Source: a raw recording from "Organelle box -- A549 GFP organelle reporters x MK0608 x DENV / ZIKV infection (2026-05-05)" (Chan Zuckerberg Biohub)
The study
Live A549 human lung adenocarcinoma cells carry one GFP organelle marker and one mCherry virus reporter. Wells combine the antiviral MK-0608 (an inhibitor of viral genome replication) or its solvent DMSO with no infection or infection by dengue or Zika virus.

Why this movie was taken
It is one field of well F2, the uninfected DMSO control, to compare with uninfected MK-0608 (30 µM) and Zika plus DMSO wells. Nobody chose it for what it shows. Top left: GFP-TOMM20 (mitochondrial outer membrane), a maximum projection that may miss part of the cells' depth. Top right: label-free phase, one plane. Bottom left: mCherry pAL17, a Zika translocation sensor; from general knowledge, such sensors are anchored in the endoplasmic reticulum and enter the nucleus once the viral protease cuts them. Bottom right: merge, GFP green, mCherry magenta. Four frames, at 0, 6, 12 and 18 h after the first; cells can move, divide or detach unseen between them. Scale 0.353 µm per pixel. Fluorescence is reduced in size, with fixed contrast and gamma 0.7; the brightest parts can saturate. Bleaching, drift and focus are uncorrected.

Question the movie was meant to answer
Without virus or drug, what do the cells, their mitochondria and the sensor's brightness and location do over 18 h, if anything changes?

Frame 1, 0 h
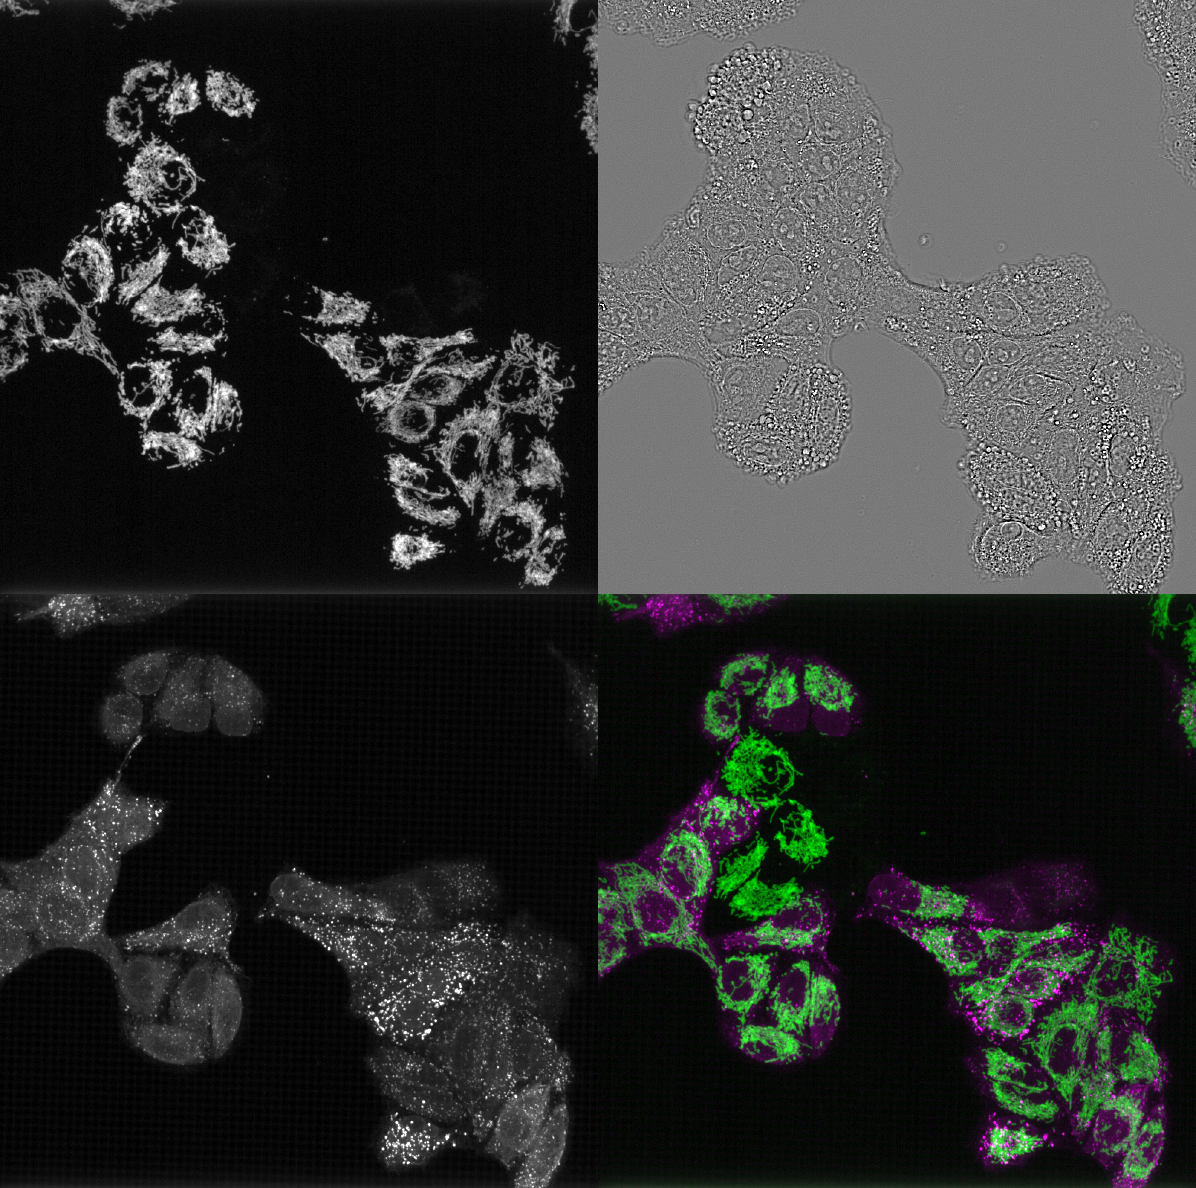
These A549 cells, a lung adenocarcinoma line that keeps some alveolar type II character, grow as cohesive epithelial islands with broad free edges; the left and right islands are already joined by a narrow bridge of cells. GFP-TOMM20 marks the mitochondrial outer membrane, where TOMM20 serves as a protein import receptor. The mCherry sensor should stay tethered to the endoplasmic reticulum until Zika protease cuts it and its fragment enters the nucleus, as in a comparable flavivirus reporter (PMC9640912). With neither virus nor drug, this well shows how both reporters vary on their own.

At the start, the cells look spread and attached, with nuclei and nucleoli visible in phase. Their mitochondria form dense threads around the nuclei, some reaching into cell extensions, with no widespread fragmentation. Several cells, mostly at island margins, are packed with refractile granules, perhaps lipid droplets or lamellar-type bodies, which phase alone cannot distinguish.

The population expresses the reporters unevenly. Some left-island cells have bright mitochondria but no detectable sensor, upper right-island cells have sensor but almost no GFP, and the left island's flank facing the right island, reaching into the bridge, holds nucleated cells with neither. Sensor-positive cells combine diffuse signal with puncta, brightest in the right-hand island. The puncta are probably aggregates or lysosomes, where mCherry resists acid quenching (PMC3931630). In the lower lobe of the left island, two nuclei are clearly dimmer than their cytoplasm, as expected for a tethered sensor; two thicker cells look evenly bright, probably because cytoplasm overlaps the nucleus.

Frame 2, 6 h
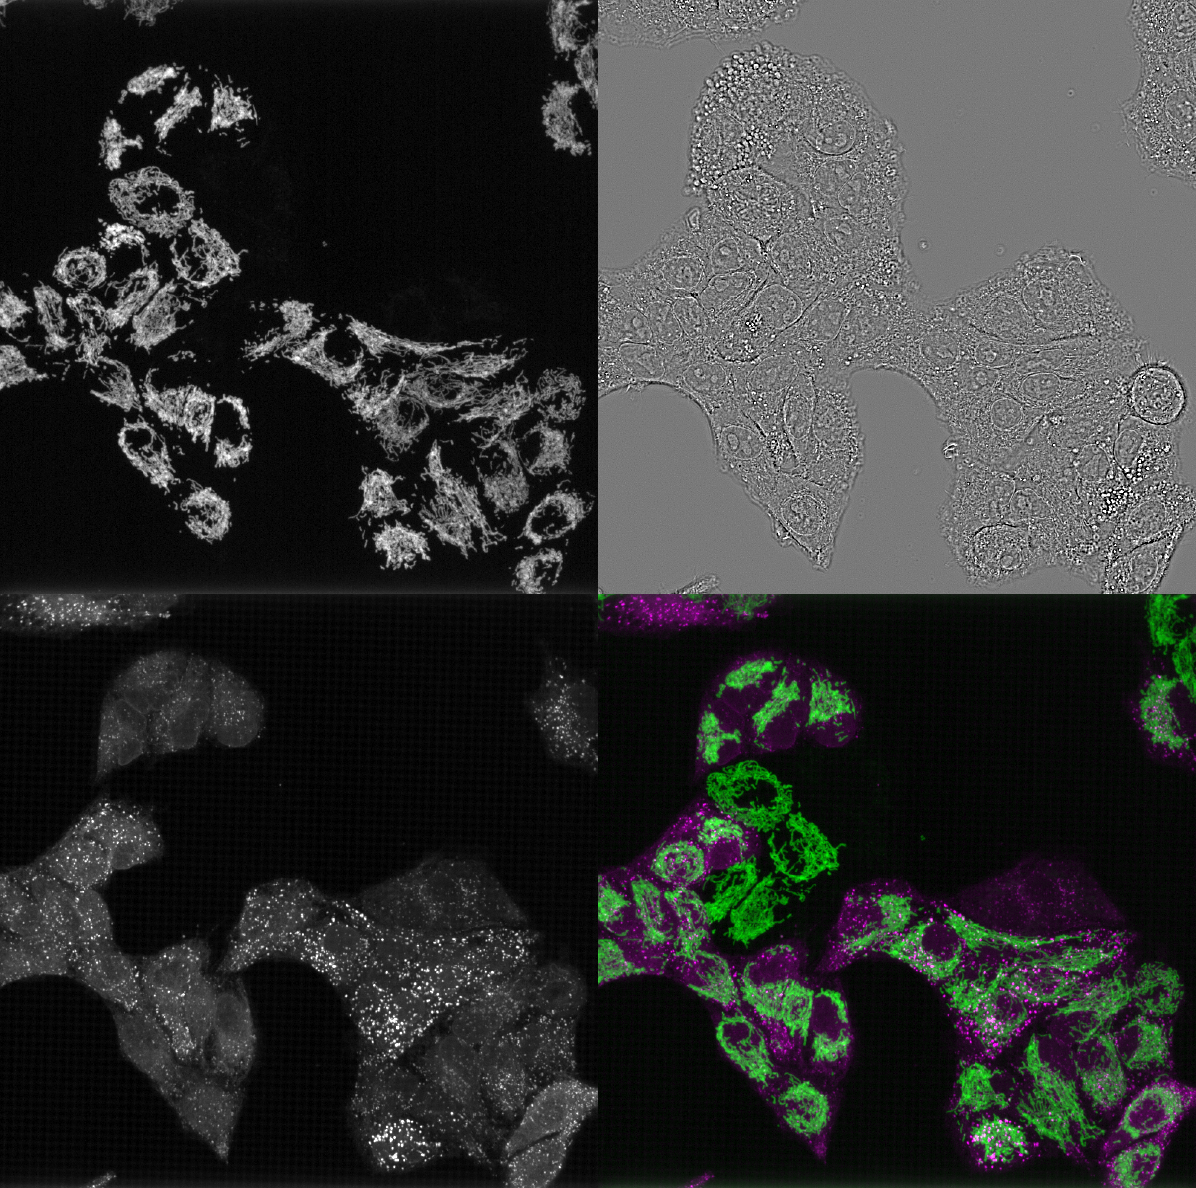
The islands are remodelling without virus or drug, through cell migration and spreading, and cells now cover about 58% of the field, up from 50%. The left island's lower lobe has pushed about 30 µm into open space as a tapering front. Sensor-positive cells of the right island have extended along the bridge toward the left island. Such advances probably combine actin-driven protrusion with retained cell–cell contacts.

The mitochondria remain threadlike. In the stretched upper cells of the right island they form long, near-parallel strands, probably following microtubules as the cells elongate. The lower lobe, and a granule-packed cell of the right island, look much less granular in phase, perhaps because the cells flattened or shifted in focus; actual granule loss is not established.

One cell at the right island's outer edge has rounded up to about 19 µm across, with its mitochondria spread around a central zone that lacks both mitochondria and much of the sensor. Condensed chromosomes would fill such a zone, so mitosis is likely, although chromosomes are not labelled. In the sensor-negative patch, a large cell has bulged and shows no nuclear outline or nucleoli, unlike its neighbours, while its mitochondria ring a clear centre. It may also be entering division, or simply be thicker than the focal plane.

The sensor remains diffuse and punctate, with no clear new nuclear accumulation. The sensor-negative cells in the left island are still negative, so the uneven expression persists over 6 h.

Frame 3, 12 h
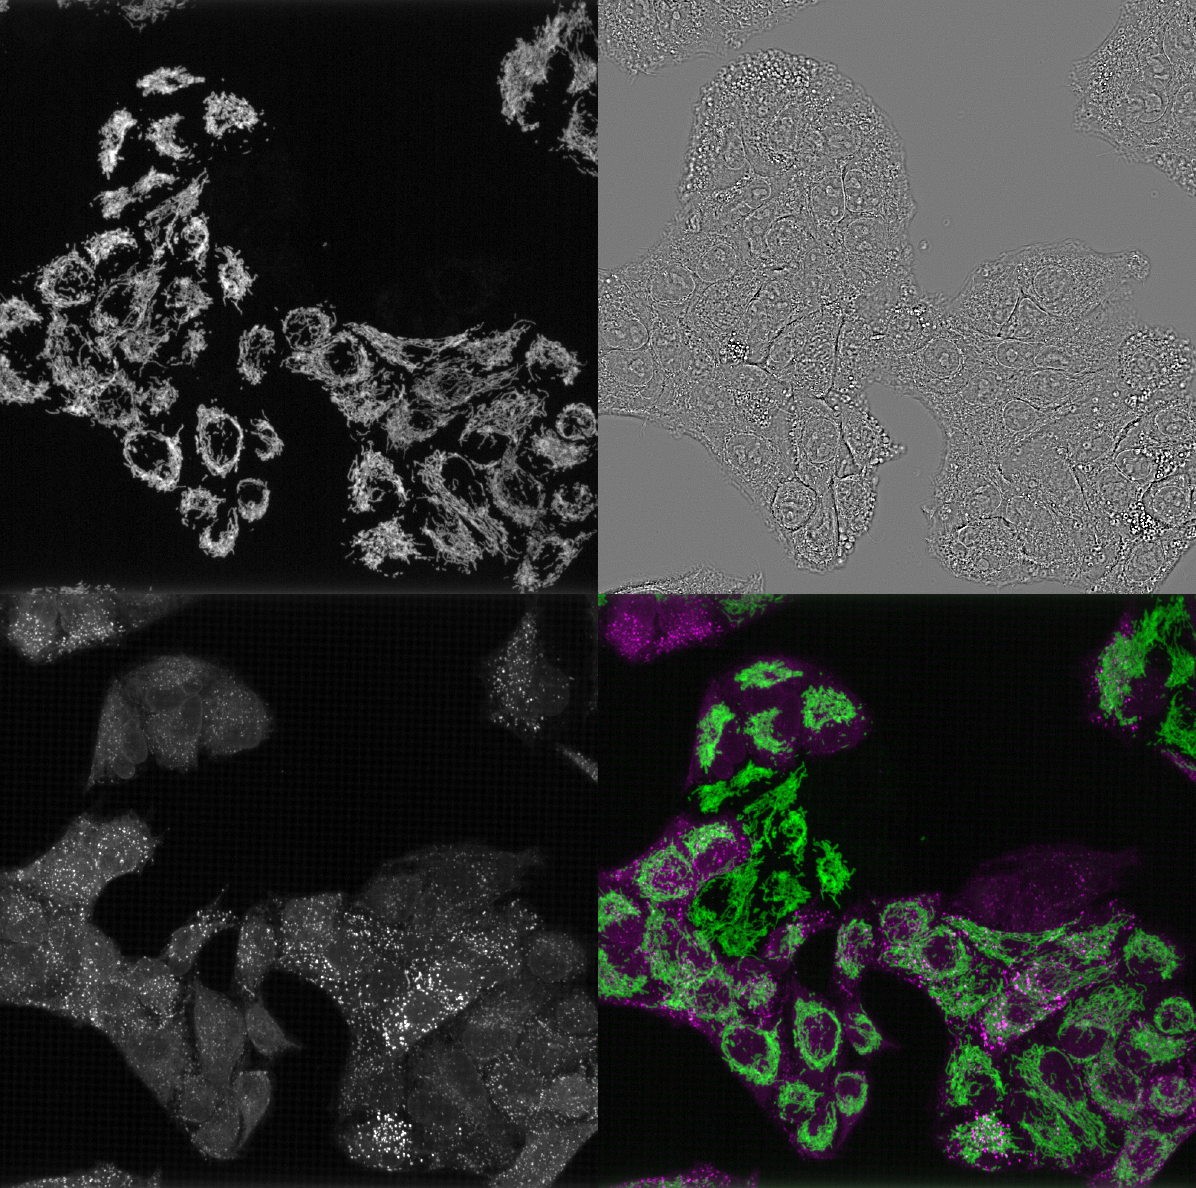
The cells are probably proliferating while they continue to migrate, and now cover about two-thirds of the field. Where the bulging cell lay in the left island's sensor-negative patch at 6 h, two close-set nuclei now lie on either side of a cell boundary, with smaller mitochondrial masses around them, as expected of a daughter pair. Elsewhere in the patch mitochondrial networks are also smaller and more numerous. The lower lobe's tip shows a similar change, with several small cells where one network lay. Division would explain these changes, but the 6 h gap also allows neighbours to move in. The rounded cell on the right island's edge is gone. Attached cells with visible nuclei occupy its place: one is packed with granules and holds its threadlike mitochondria to one side, and its neighbour's mitochondria ring the nucleus. That favours completed mitosis over death, although detachment and replacement remain possible.

The tapering front has become blunt and granular; its tip has barely moved while the lobe has widened, so its advance was not steady. Sensor-positive cells now approach each other across the bridge, and the island at the upper right has spread inward.

Mitochondria remain mostly threadlike, including the right island's parallel strands. The sensor's puncta persist, strongest in the same right-island regions, with no clear new nuclear enrichment. The negative patch still lacks sensor despite this turnover, consistent with inherited non-expression.

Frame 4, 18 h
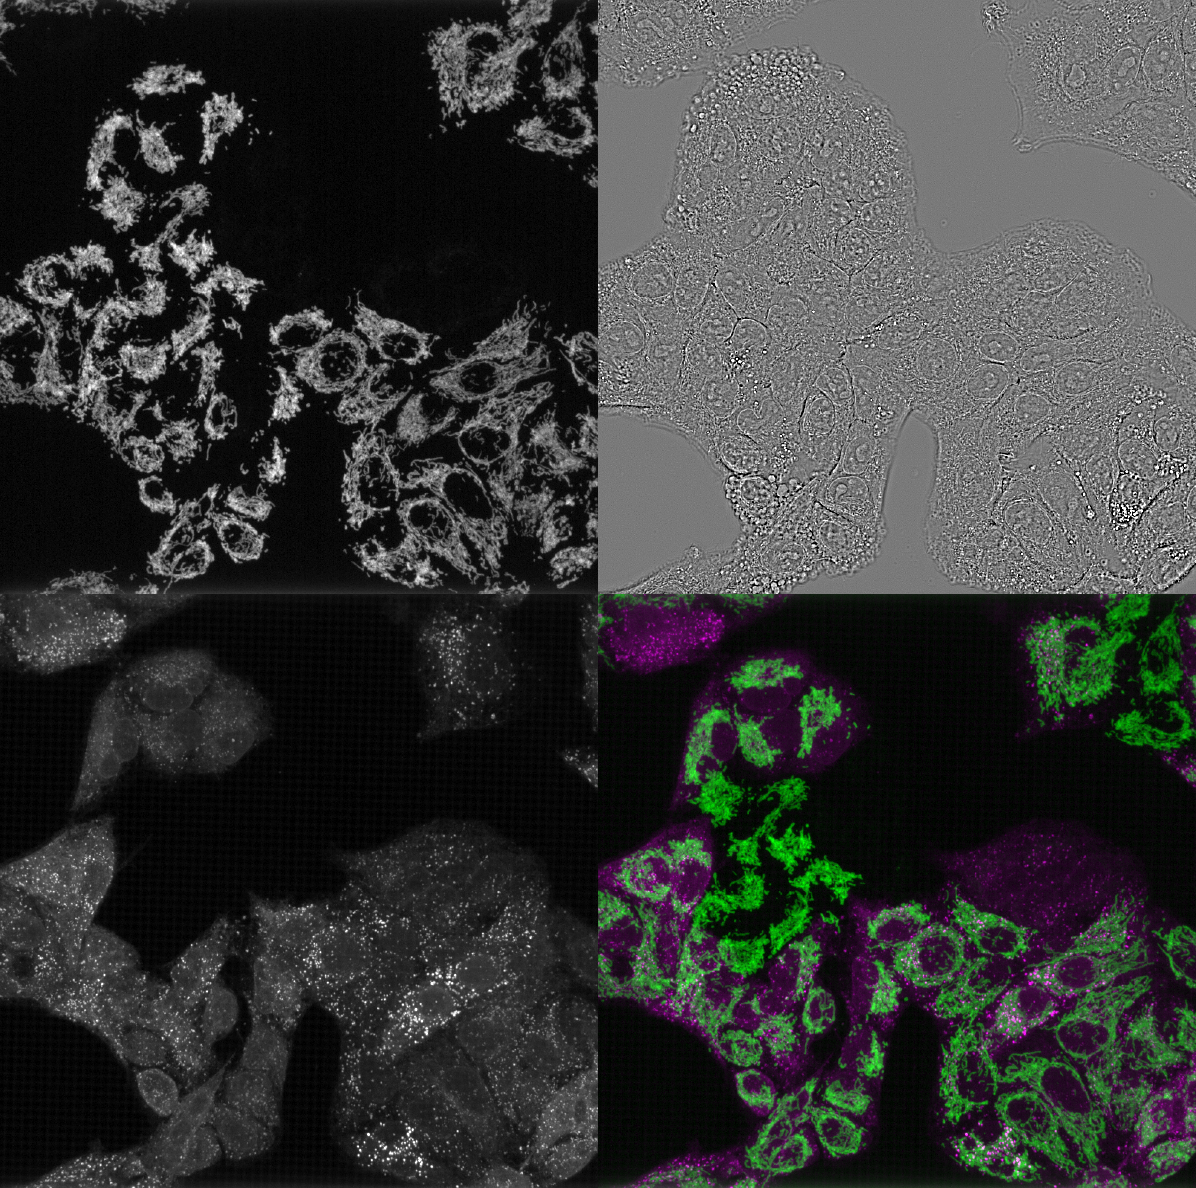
The islands, linked from the start by a narrow bridge, are consolidating into a broad sheet that covers about three-quarters of the field. The bridge has thickened on both edges, from roughly 45 to 70 µm at its waist, and a column of sensor-positive cells now lines the lower lobe, narrowing the open space beside it to a cleft. Cells from below have met the lobe's tip, and the upper-right island has advanced again. Migration and spreading can explain this closure, with division probably adding cells.

In the sensor-negative patch, mitochondria have gathered into compact, separate clumps, probably because crowding leaves each cell less spread area. In the right island, the band of parallel strands along the upper margin has broken up into networks around nuclei, but elongated cells just inside still carry roughly aligned threads, so alignment follows the shape of individual cells. Threads persist, arguing against general fragmentation.

The sensor's puncta remain concentrated in similar right-island regions, though the brightest have faded, while the negative patch stays dark. Nuclei at the top of the left island are dimmer than their cytoplasm with faintly bright rims, the pattern expected of a sensor held in the ER and nuclear envelope. The conspicuous smooth ovals near the lower lobe have mitochondria inside their outlines, so they are compact cell bodies rather than nuclei filled with cleaved sensor. They could mislead scoring by shape alone, but no nucleus stands out as in the Zika-infected well, where converted nuclei are mostly 2.5–7 times brighter than their cytoplasm.

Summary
These uninfected A549 cells behave as a growing, mobile epithelium carrying two unevenly expressed reporters. TOMM20 marks mitochondria, whose layout changes with cell shape. The mCherry sensor should stay at the ER without viral protease. At 0 h the cells form cohesive islands, two of them already joined by a narrow bridge; mitochondria are threadlike and the sensor is both diffuse and punctate. By 6 h the lower lobe has advanced about 30 µm as a tapering front, sensor-positive cells have extended along the bridge, and one edge cell has rounded around a zone free of mitochondria, probably for mitosis; a large cell in the sensor-negative patch has bulged and shows no nuclear outline. By 12 h attached cells, one full of granules, occupy the rounded cell's place, two close-set nuclei lie where the bulging cell was, and the front is blunt, which together suggest division. By 18 h the bridge has thickened and the islands form a broad sheet, leaving a cleft beside the lobe. Mitochondria in the negative patch are compact, and the right island's upper band of parallel strands has broken up, though elongated cells inside keep aligned threads. Migration, spreading and probably proliferation together explain this.

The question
The movie answers it partly. The cells stay mostly attached, rearrange and close gaps, with no widespread death; they cover about 50, 58, 66 and 75% of the field in the four frames. Mitochondria reorganise locally but remain largely threadlike, without general fragmentation. Sensor brightness averaged over cell area stays within about 3%, while GFP within labelled mitochondrial regions falls about 16%. Puncta rise in number roughly with cell area, but the brightest fall by about half. Similar fading in another field of this well and in one uninfected MK-0608 field makes bleaching or dilution by growth plausible. No nuclear shift appears: the nuclei measured range from dimmer than their cytoplasm to about as bright, and the smooth ovals at 0 and 18 h are better explained by compact or thick cell bodies. In one Zika field, by contrast, many nuclei are mostly 2.5–7 times brighter than their cytoplasm at 18 h. Six-hour gaps prevent tracking of divisions or losses. One field without nuclear or ER markers cannot establish normal variability or any drug or virus effect.

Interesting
First, reporter expression is patchy in a stable way. The sensor-negative, GFP-positive patch stays contiguous from 0 to 18 h and enlarges by nearly half, the flank beside it stays negative for both reporters, and the upper right-island cells keep weak sensor and almost no GFP. This may be clonal inheritance of separate reporter silencing or loss. I am confident of the pattern, moderately of the cause. Frequent imaging with a nuclear marker, then genotyping sorted cells, would test it.

Second, intense sensor puncta persist in particular right-island cells, including one near its lower edge. They could be lysosomes holding acid-resistant mCherry (PMC3931630), or aggregates; confidence is low to moderate. LAMP1 co-imaging and lysosomal inhibition would separate these.

Third, refractile granules persist at the left island's upper margin but fade from the lower lobe at 6 h, and granular areas reappear there by 12–18 h. Local storage or secretion might vary, but flattening or focus could explain it; confidence is low. In other work, prolonged culture was needed to promote multilamellar bodies in A549 (PMC5085087), so lipid droplets are at least as likely. Phase z-stacks with lipid-droplet dye and a lamellar-body marker such as ABCA3 would help.

